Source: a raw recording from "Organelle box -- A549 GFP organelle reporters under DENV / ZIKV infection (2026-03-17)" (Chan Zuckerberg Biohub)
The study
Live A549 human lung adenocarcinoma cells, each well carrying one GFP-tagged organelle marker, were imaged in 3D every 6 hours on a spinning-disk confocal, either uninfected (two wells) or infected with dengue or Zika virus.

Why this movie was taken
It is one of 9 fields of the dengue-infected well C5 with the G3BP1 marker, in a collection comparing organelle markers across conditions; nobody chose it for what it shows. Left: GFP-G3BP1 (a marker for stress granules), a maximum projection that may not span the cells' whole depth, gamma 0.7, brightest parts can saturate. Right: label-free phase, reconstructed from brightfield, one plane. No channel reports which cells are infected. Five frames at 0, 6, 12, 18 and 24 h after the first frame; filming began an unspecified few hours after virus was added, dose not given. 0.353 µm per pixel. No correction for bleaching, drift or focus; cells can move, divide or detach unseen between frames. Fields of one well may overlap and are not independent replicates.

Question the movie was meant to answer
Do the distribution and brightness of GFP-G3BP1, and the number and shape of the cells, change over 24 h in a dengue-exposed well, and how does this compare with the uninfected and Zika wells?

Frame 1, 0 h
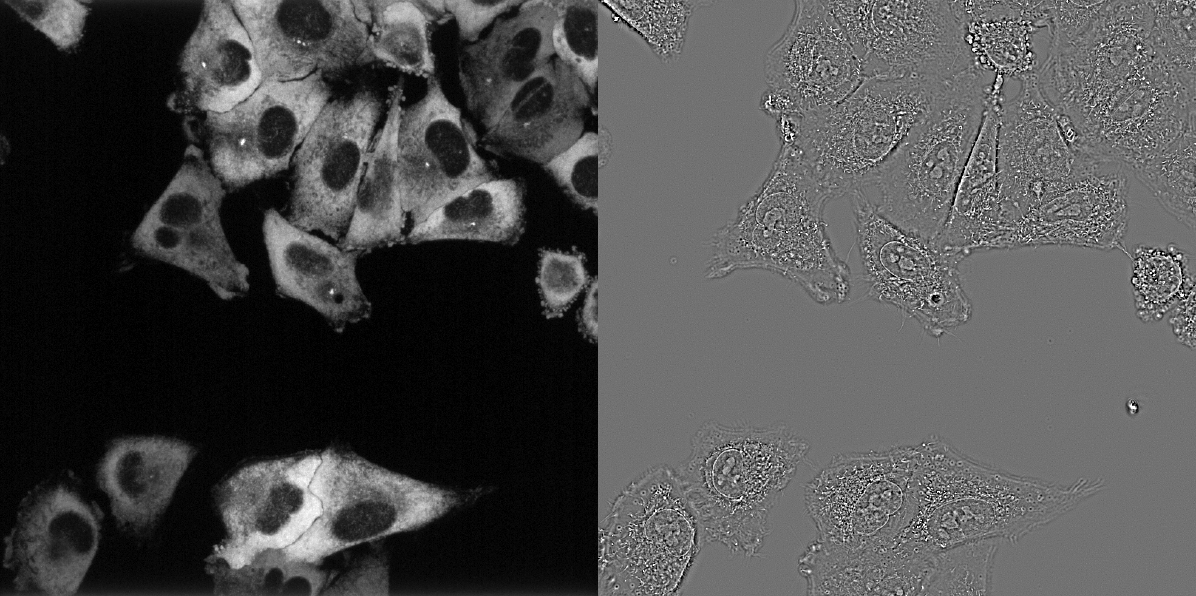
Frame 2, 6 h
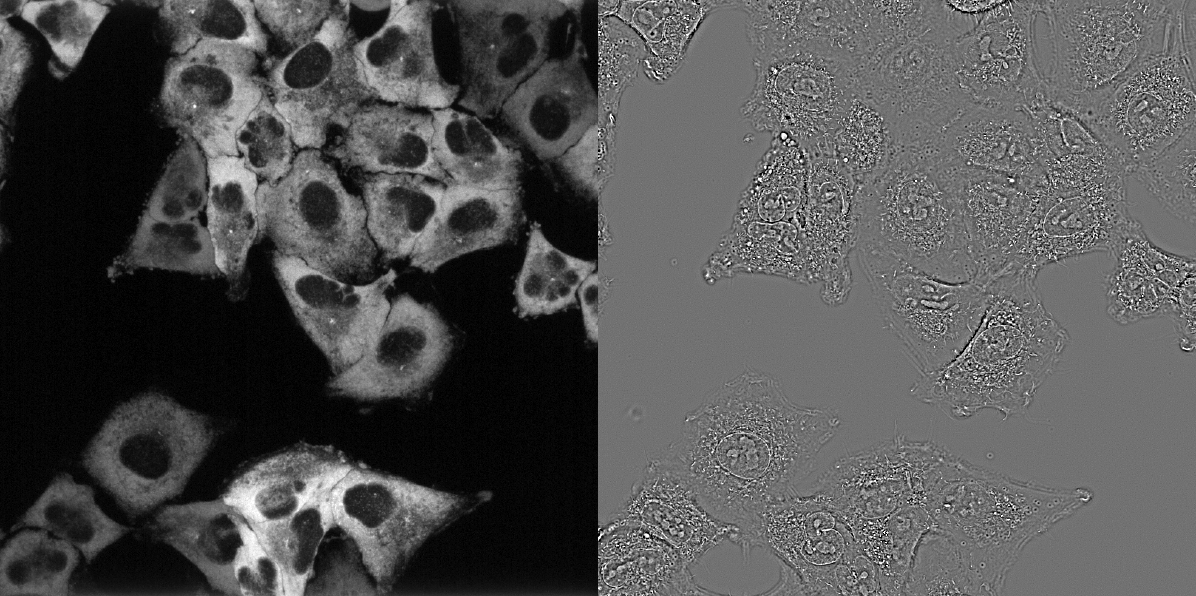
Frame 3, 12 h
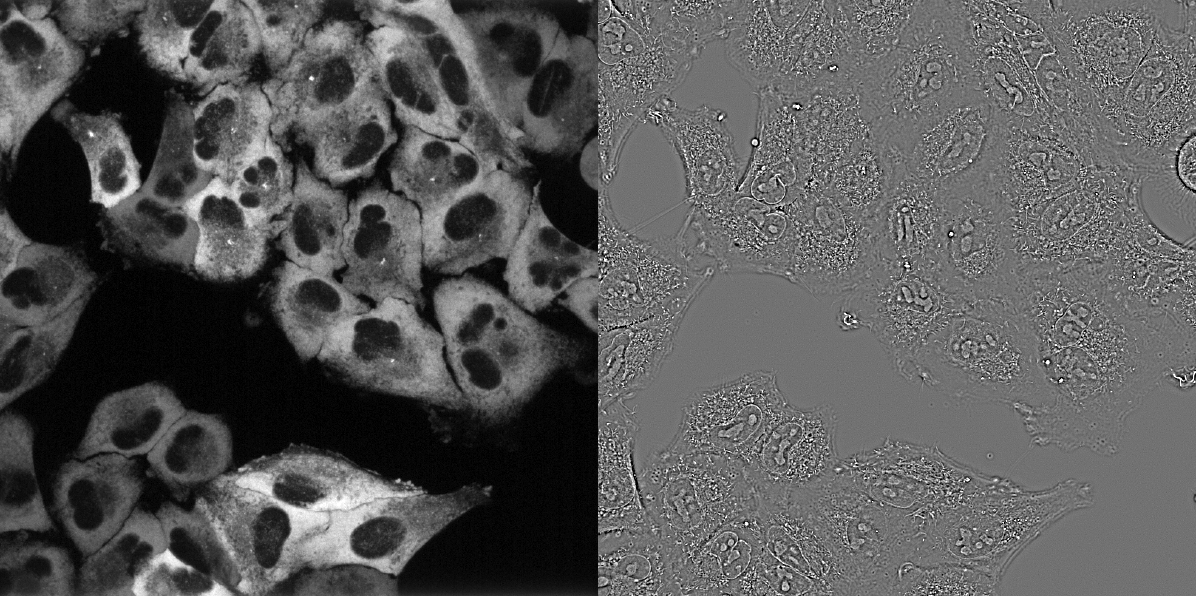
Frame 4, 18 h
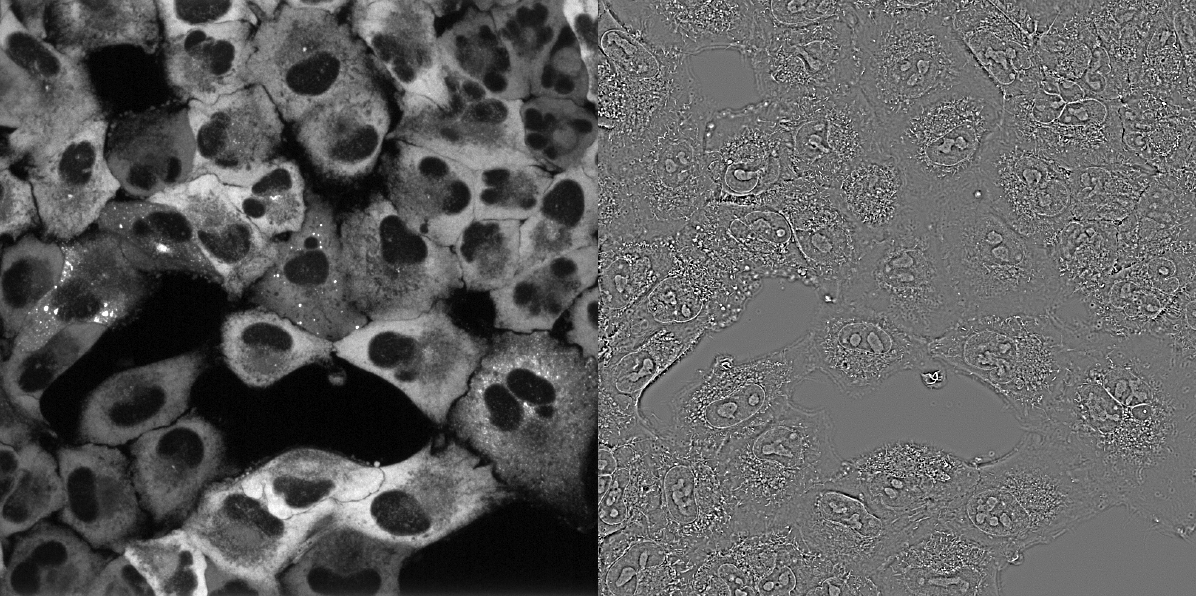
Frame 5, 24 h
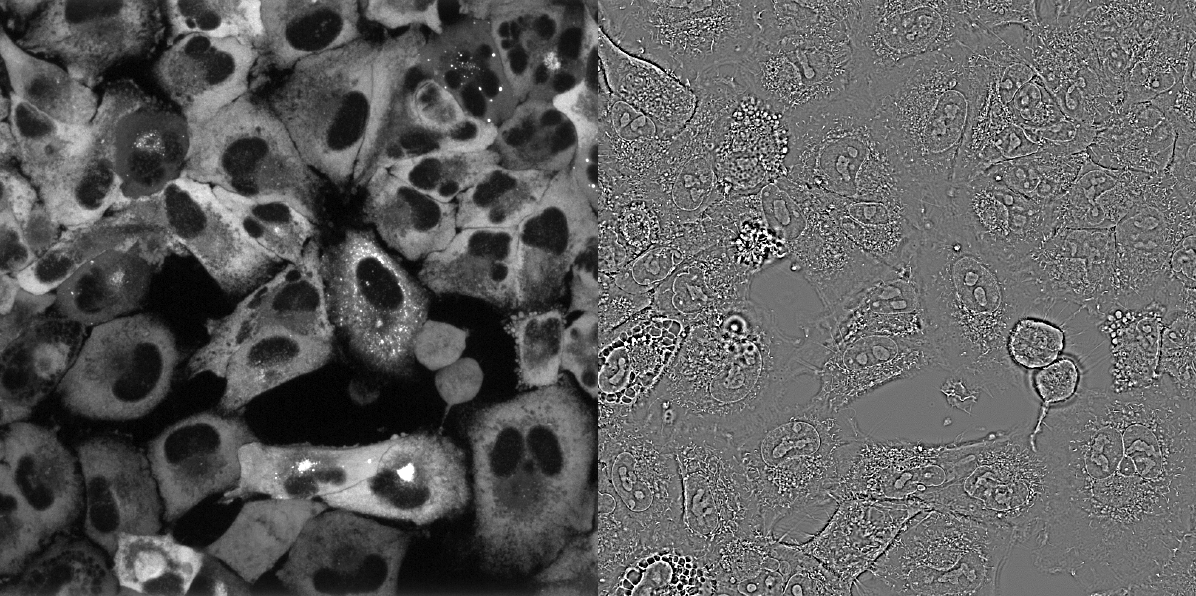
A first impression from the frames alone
Two adjacent cells each build one dense G3BP1 mass beside the nucleus within the same 6 h interval. Seen: the bright cells here have diffuse G3BP1 at 18 h. At 24 h two touching cells, probably the same ones, each carry a saturated mass next to the nucleus; the left one is broken into grains and the right one is compact. Established: material gathered along microtubules toward the centrosome often ends as one juxtanuclear body, and flavivirus replication membranes also concentrate near the nucleus. Inference: the grainy and compact forms could be two stages of coalescence. Similar timing in neighbours could reflect sister cells, cell-to-cell infection or high GFP-G3BP1 level. The notes report similar masses in another dengue field and none in the uninfected fields.

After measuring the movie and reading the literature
Dengue-well cells gather G3BP1 beside the nucleus
In three fields of one dengue-exposed well, cells began at 18-24 h of filming to pile the stress-granule protein G3BP1 into a clump beside the nucleus; two uninfected fields showed none, but one Zika field showed one clear clump and several looser ones, and nothing in the images marks which cells are infected.

G3BP1 normally fills the cytoplasm and condenses into stress granules when translation stalls. The first reader saw two touching cells of a dengue-exposed field each build one dense mass beside the nucleus between 18 and 24 h.

What decides the cause could not be tested: nothing marks infection, centrosome or viral RNA, and there is one dengue well.

The observation holds. None of three bright touching cells had a mass at 18 h; both of two did at 24 h. Which of the three became the left cell is uncertain. Each mass covers about 15 µm² and exceeds its cytoplasm at least 3.3 and 2.8 times. Clipping may make the right one look more compact than it is. Phase shows flat cells with intact nuclei and no separate body.

The pair is one example of something commoner. Sorting detector hits by eye gave 7 juxtanuclear hits at 18 h and 24 at 24 h (23 cells) across three dengue fields, none at 0-12 h, and none in two uninfected fields. Of these 31, 12 have no clipped pixel and several are faint or diffuse; thick perinuclear cytoplasm or stacked granules in the projection could account for some of those. Hits occur in dim and bright cells (10th to 90th percentile of cytoplasm, median 47th), so high expression alone does not explain them.

The Zika field weakens a dengue-specific claim. It has mainly round scattered granules, which spread by 18 h, and one clear mass, but also about ten looser juxtanuclear clusters or patches, and the detector alone counts as many hits there as in dengue fields (26 against 19, 18 and 26). One uninfected cell also shows bright puncta.

The interpretation is partly supported. Juxtanuclear gathering in a virus-exposed well is seen; transport to the centrosome and coalescence from grains to one body are untested. Similar timing in neighbours is unremarkable, since every hit falls in the last two frames.

Best explanation: late, virus-associated gathering of G3BP1 near the nucleus. Stress granules simply collected there are the main rival. Nearest in print is the aggresome-like one-sided clustering of Zika and West Nile replication vesicles in A549; perinuclear sequestration of G3BP1 by Japanese encephalitis virus is cited in PMC5531678, and dengue RNA meets G3BP1 in puncta in HuH-7. What is left as new is the live appearance of such masses in dengue-exposed A549, a new case of a known kind. Decisive next: replicate wells scored blind, stains for dsRNA, NS3, pericentrin and ubiquitin, and denser time-lapse.

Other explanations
1. Ordinary stress granules gathered near the nucleus, about 20%. For: some dengue cells hold both scattered round granules and a grainy mass; the Zika field has juxtanuclear clusters of such granules. Against: several dengue mass cells show few or no peripheral granules.
2. RNase L-dependent G3BP1 bodies, about 5% for the masses. Wild-type A549 make these in response to dsRNA. Better match to scattered puncta than to one large mass (inference).
3. Aggregation of highly expressed GFP-G3BP1, about 5%. For: the pair is fairly bright (65th and 79th percentile). Against: other masses sit in dim cells, and uninfected fields of similar mean brightness have none.
4. Dying or crowded cells, or a well effect, about 8%. Against: the pair is flat with intact nuclei, and cell-covered area at 24 h is similar (28,300-37,200 µm² dengue, 30,500 and 36,500 µm² uninfected). A well effect cannot be excluded.
5. Imaging artefact, about 2%. A maximum projection can stack granules from different depths or brighten thick perinuclear cytoplasm, and could create some of the faint diffuse hits; clipping can merge grains. Neither would make compact clipped masses in some cells and not their neighbours in the same frame. Because the projection may not span the cell, absences are weaker evidence.

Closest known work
Nearest opened: PMC13288479 (passages). West Nile and Zika in A549: replication vesicles cluster on one side of the nucleus by 24-40 h as aggresome-like structures with ubiquitin and HDAC6. Same: cell line, place, timescale. Differs: no dengue in the passages read; G3BP1 used only as a stress granule marker (about 30% of West Nile-infected cells); fixed cells.
PMC5531678 (passages): Zika moves TIAR to perinuclear foci with viral RNA in Vero; its discussion cites Japanese encephalitis virus capsid sequestering G3BP1 and USP10 in the perinuclear region via Caprin-1. That original (PMC3536427) could not be opened.
PMC4081823 (passages): dengue-2 in HuH-7; G3BP1 in puncta with viral 3'UTR RNA at 24 h (caption of Fig S6). No single juxtanuclear mass in the passages.
PMC6613768 (passages): Zika redistributes stress granule proteins; G3BP1 colocalises with envelope in Huh7.
PMC5225315 (passages): dengue suppresses stress granules in Huh7, unlike the granules seen here.
PMC10830107 (passages): G3BP1 condenses viral RNAs; wild-type A549 make RNase L-dependent bodies.
Left as new: live appearance of a juxtanuclear G3BP1 mass in dengue-exposed A549. Opened papers were read in passages, so an unseen mention is possible.

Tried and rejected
Three detectors failed to separate masses from bright strips and edges; two of them gave many hits in uninfected fields and none is used. The strict one finds the pair, so it detects a visible case, but missed the large mass of DENV_7 at 18 h near (327,432) and mixes in round granules, edges and dots. Its 24 h counts do not separate dengue (19, 18, 26) from Zika (26), and one uninfected field reaches 10-11. The 31 hits are therefore a by-eye, unblinded selection.
One uninfected field (uninfected1_3, 6-12 h) contains a cell with many bright puncta, so G3BP1 granules are not absent without virus; it has no juxtanuclear mass.
Expression-only explanation tested and not supported. Grain-to-compact maturation untestable at 6 h spacing. Cells were not counted, so no fraction of cells is given. Four further listed fields (DENV_6, ZIKV_2, uninfected1_5, uninfected2_8) were not opened because of the limit of five.

